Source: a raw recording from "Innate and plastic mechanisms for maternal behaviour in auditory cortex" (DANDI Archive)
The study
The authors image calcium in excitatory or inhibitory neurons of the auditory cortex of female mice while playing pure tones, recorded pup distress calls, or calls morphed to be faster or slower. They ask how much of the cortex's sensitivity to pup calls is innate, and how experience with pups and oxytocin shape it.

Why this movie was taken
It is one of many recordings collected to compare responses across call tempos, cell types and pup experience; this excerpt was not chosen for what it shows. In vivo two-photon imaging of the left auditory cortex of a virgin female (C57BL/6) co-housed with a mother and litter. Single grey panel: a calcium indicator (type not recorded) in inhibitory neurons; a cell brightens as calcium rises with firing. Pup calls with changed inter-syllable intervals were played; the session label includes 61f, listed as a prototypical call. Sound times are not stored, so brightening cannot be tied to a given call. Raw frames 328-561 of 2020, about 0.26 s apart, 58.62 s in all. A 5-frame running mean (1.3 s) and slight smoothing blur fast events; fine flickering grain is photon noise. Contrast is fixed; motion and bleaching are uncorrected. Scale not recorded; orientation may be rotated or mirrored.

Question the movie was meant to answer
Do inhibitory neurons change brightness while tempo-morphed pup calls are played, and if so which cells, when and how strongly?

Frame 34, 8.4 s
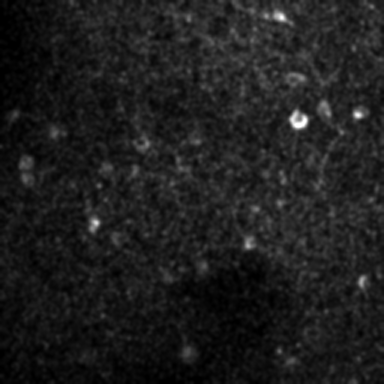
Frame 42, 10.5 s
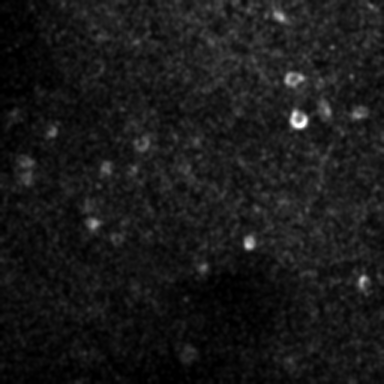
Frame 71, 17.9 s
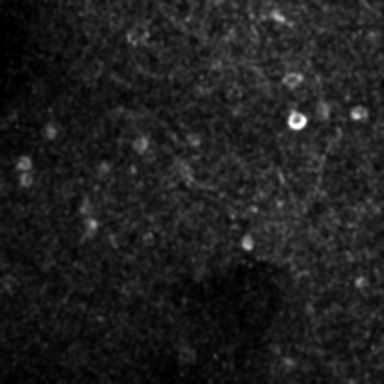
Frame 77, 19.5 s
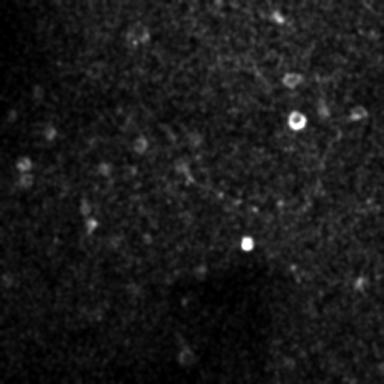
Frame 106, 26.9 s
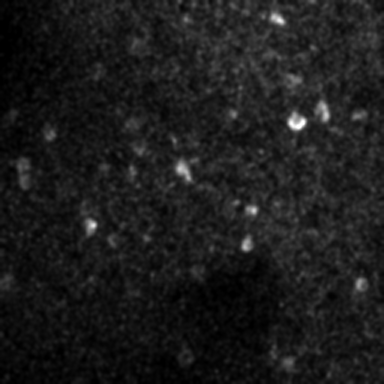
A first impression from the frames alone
One short process lights up in every neuropil episode, more reliably than any soma. Seen in the close-ups: a short streak or pair of dots below the brightest neuron appears at nearly the same place at 8.2 to 8.4, 17.9 to 18.2, 28.4, 39.2 and 49.1 s. It is clearest as a rod at 17.9 to 18.2 s. It is not evident at 10.0, 19.5, 29.9, 39.9 or 50.2 s, so it is confined to the rise and peak. A weak streak also shows at 31.7 s. It recurs although the tissue depth differs between 28.4 or 39.2 s and 49.1 s, so a single focus position does not explain it. Inference: it may be a dendrite or axon of a reliably driven inhibitory cell outside the plane, while the visible somata respond in only some episodes. The notes treat the neuropil as one sum and do not describe this segment.

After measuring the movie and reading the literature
One tiny nerve fibre joins every tissue-wide flash
In the auditory cortex of one mouse played pup calls, one short fibre-like streak brightened well above its surroundings in all five tissue-wide calcium flashes of a one-minute clip, which none of 39 bright spots (mostly cell bodies) did as strongly; its parent cell and its link to the calls are unknown.

Three tests that the interpretation needs cannot be run here: sound times are not stored, there is no z-stack, and the raw frames are already averaged. The search for a parent cell within the plane was negative. What follows concerns one segment, five events, one movie, one animal.

Inhibitory cells in this field brighten irregularly, but the diffuse glow of their branches rises together in five large events about 10.2 s apart. The spacing hints at repeated calls; that is inference.

Within the glow one short rod, below the brightest ring-shaped cell, lights up in five of five events. After subtracting flanking neuropil its mean z is 4.4 to 8.6, and none of 1200 equally shaped random segments comes close. None of 247 process-like segments, 69 of them of similar baseline, exceeds z 3 in more than three events. It is the strongest five-of-five place in the field (5.4, next 2.8), and 200 random sets of event times give at most 2.14 anywhere. Taking frames whose averaging windows do not overlap gives the same five of five, so the running mean did not create it, although smoothing may have merged two dots into a rod.

The comparison with somata is weaker than the first reader wrote. Of 39 bright sites, mostly somata, none exceeds z 3 in all five, the best reaching three. By a looser test of local rise, two of the 39 also score five of five, as does one of 247 ridge segments. The rod is thus the strongest consistent responder above its own baseline, not the only one.

Other corrections: it spans most of each event rather than only its rise, and peaks with the neuropil or a frame later. It fires at 32 s when neuropil is flat and is silent in four weaker neuropil bumps, so 'every episode' means the five large ones. Motion is unlikely, since quiet frames at matched position average 3-9 against 30-49, though one reaches 27 and depth is matched only by proxy. Gain change is excluded, as some somata stay flat while neuropil rises.

The likeliest account is a piece of axon or dendrite of an out-of-plane cell. Overlapping boutons remain a real rival, because the brightest part shifts along the rod.

No other opened movie shows this field; a weaker, dot-like site occurs in one of three. The source paper could not be opened; its record mentions nothing comparable. The nearest opened paper, PMC5928246, already shows sound-evoked local dendritic transients in mouse auditory cortex. What is left as new is one unassigned example, of modest interest.

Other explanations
1. Several boutons or branches from different cells overlapping into a rod: about 20%. For: upper and lower parts change in proportion; trace correlates 0.77 with neuropil. Against: the 32 s event without neuropil and silence in weaker bumps.
2. Movement of a static bright process into the plane: about 7%. For: depth varies, one matched quiet frame reaches 27, and xy matching is only a proxy for depth. Against: episodes occur at different offsets, matched quiet frames average 3-9 against 30-49.
3. Selection among many fibres: presence in 5/5 is not chance (200 random time sets reach at most 2.14 against 5.4), but its rank as 'most reliable' is partly selection, since some fibre must rank first.
4. Running mean, smoothing, or excerpting: the 1.3 s mean lengthens each event and the 1.1 px smoothing can merge two dots into a rod, so duration and shape are affected; they cannot create five events 10 s apart at one place, and non-overlapping frames give the same 5/5. The excerpt (234 of 2020 raw frames) limits the claim to five events. A single plane, not a projection, so no overlay of depths beyond the optical section.
5. Gain change or light leak: under 1%; some somata are flat while neuropil rises 17-50%.
6. Local dendritic spike or chandelier cartridge: possible, under 3%, untested.

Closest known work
Nearest opened: PMC5928246 (passages): two-photon imaging in mouse auditory cortex of local calcium transients in dendrites of a single labelled layer 2/3 neuron, some evoked by sound. Same: subcellular, sound-related activity in this area. Differs: electroporated cell with known parent, not a population of inhibitory cells, no pup calls. Left as new: only one example of an orphan segment active in 5/5 population events in an inhibitory-cell recording.
PMC9233502 (opened passages): sensory-evoked calcium in dendrites of auditory-cortex L2/3 pyramidal cells. Differs: excitatory cells, tones, learning.
PMC6664352 (opened passages): review; bouton signals follow presynaptic spikes and are fast, dendritic signals can be back-propagated, neuropil contaminates. Explains the finding in general terms.
PMC9640570, PMC11785373, PMC6821494 (not opened, abstract openings only): dendritic spikes or supralinear integration in interneurons; mostly global transients in pyramidal dendrites.

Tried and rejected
Rejected as full explanations: photon noise and look-elsewhere (random segments, ridge segments, field scan, shifted and random event times); neuropil leak (flanking subtraction); xy motion (matched frames; a check, depth only by proxy); gain or light leak; running mean (non-overlapping frames).
Came out negative: parent-cell search; lead over neuropil, as it peaks with it or 0.26 s later; repeat in other fields. Not resolvable: true duration; fits favour 2-3 raw frames of drive and decay of 0.6 s or less, but the 1.3 s mean forbids a firmer number.

